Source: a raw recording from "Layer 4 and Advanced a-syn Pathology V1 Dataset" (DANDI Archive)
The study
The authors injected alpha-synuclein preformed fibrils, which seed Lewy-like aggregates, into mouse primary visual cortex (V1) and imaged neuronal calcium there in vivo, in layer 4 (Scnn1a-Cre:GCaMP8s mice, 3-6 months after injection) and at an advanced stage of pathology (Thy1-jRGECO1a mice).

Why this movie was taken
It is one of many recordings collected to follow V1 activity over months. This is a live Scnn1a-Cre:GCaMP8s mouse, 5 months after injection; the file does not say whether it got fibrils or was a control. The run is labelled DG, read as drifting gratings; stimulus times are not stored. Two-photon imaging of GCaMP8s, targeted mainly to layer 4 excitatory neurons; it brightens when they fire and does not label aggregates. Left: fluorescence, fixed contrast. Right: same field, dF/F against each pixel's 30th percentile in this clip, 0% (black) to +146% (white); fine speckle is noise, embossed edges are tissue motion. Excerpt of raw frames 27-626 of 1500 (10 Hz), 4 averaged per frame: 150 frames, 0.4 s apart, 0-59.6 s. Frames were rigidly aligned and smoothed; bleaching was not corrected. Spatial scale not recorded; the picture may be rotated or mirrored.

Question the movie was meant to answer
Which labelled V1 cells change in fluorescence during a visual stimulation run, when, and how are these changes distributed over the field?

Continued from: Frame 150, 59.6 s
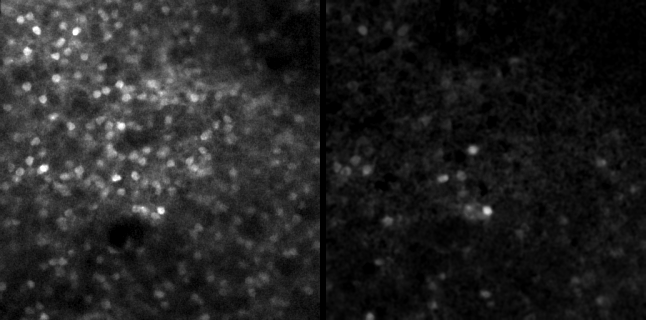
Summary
Layer 4 excitatory neurons of V1 receive visual thalamic input and combine it with local excitation and inhibition. Their spikes admit calcium that brightens GCaMP8s. Throughout the minute, scattered subsets fired in staggered, overlapping turns. Activity was densest early: about 50 somata were more than 50% above baseline at 2.4 s, but no more than about 15 in later samples. Neuropil, which pools dendrites, axons and out-of-focus light, swelled and fell by roughly 10-20% on a rhythm of about 4 s: surges from 13.2 to 57.2 s averaged 4.0 s apart, with deep lulls near 18.8, 22.8, 31.2, 38.8 and 58.4 s. Each cycle reached the far lower side first and the upper left about half a second later. Strong rises in single somata were about 1.4 to 1.9 times as frequent around the rising phase as in the rest of the cycle. Neuropil led some cells (8.0-8.8 s), rose with others (26.8 s) and followed a few (42.8 s). Many cells faded within seconds, whereas two upper somata stayed bright from about 31.6 to 38 s. Close neighbours often took opposite courses, which global brightness changes cannot explain. Sideways slips of less than a pixel embossed some frames, but the pattern of quiet cells stayed stable, so focal shifts probably did not make the surges. Because bright and dim tissue changed nearly in proportion, light level or vascular absorption may add to them.

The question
The movie answers this partly. It shows clearly that individual somata change, when they do so, and that active cells are sparse and scattered, sometimes in pairs or small clusters. Examples are the central and far-side cells at 0.0 s, the two upper somata, left pair and cell right of centre at 36.0 s, the left and gap-margin cells at 45.2 s, and the group above the large dark gap at 59.6 s. At 19.6 s few are active. The 4 s rhythm keeps nearly the same phase relative to recording start in five other runs of this dataset, including other mice, so a schedule fixed to the recording, probably the stimulus, is a better explanation than spontaneous waves alone. Which grating drove which cell cannot be told without stimulus times, and nothing can be attributed to alpha-synuclein. Dimmer, weakly labelled regions may hide responses, and steadily active cells would set a high baseline and look silent.

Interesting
1. A roughly 4 s surge crosses the field in order. Input sweeping the visual map, a travelling cortical wave or a vascular response could do this. Grating-driven neuropil responses are known in layer 2/3 of V1 (PMC5519560); calcium-insensitive GFP also changes with gratings and running, by about 1% at running onset (PMC12119086). I am confident of the rhythm and order, less of the cause. Stimulus times, a calcium-independent marker and recording in darkness would test it.

2. Some neurons return in different company. A soma in the upper left quadrant is raised at 0.0 and 19.6 s, one right of centre at 36.0 and 45.2 s, and one at the bottom edge at 0.0, 45.2 and 59.6 s. Shared tuning or recurrent excitation could re-form partial ensembles, but some apparent repeats are really neighbouring cells, as below the large gap at 29.2 and 52.4 s. Tracked traces across repeated gratings would separate these.

3. Two upper somata outlast deep lulls, dipping in step with the field but staying bright, and at 45.2 s others stay bright as neuropil falls. Strong tuning, intrinsic bursting or local excitation might sustain them; aggregate-related hyperexcitability is only a guess. Aligning stimulus times and staining the same cells for phosphorylated alpha-synuclein would help.

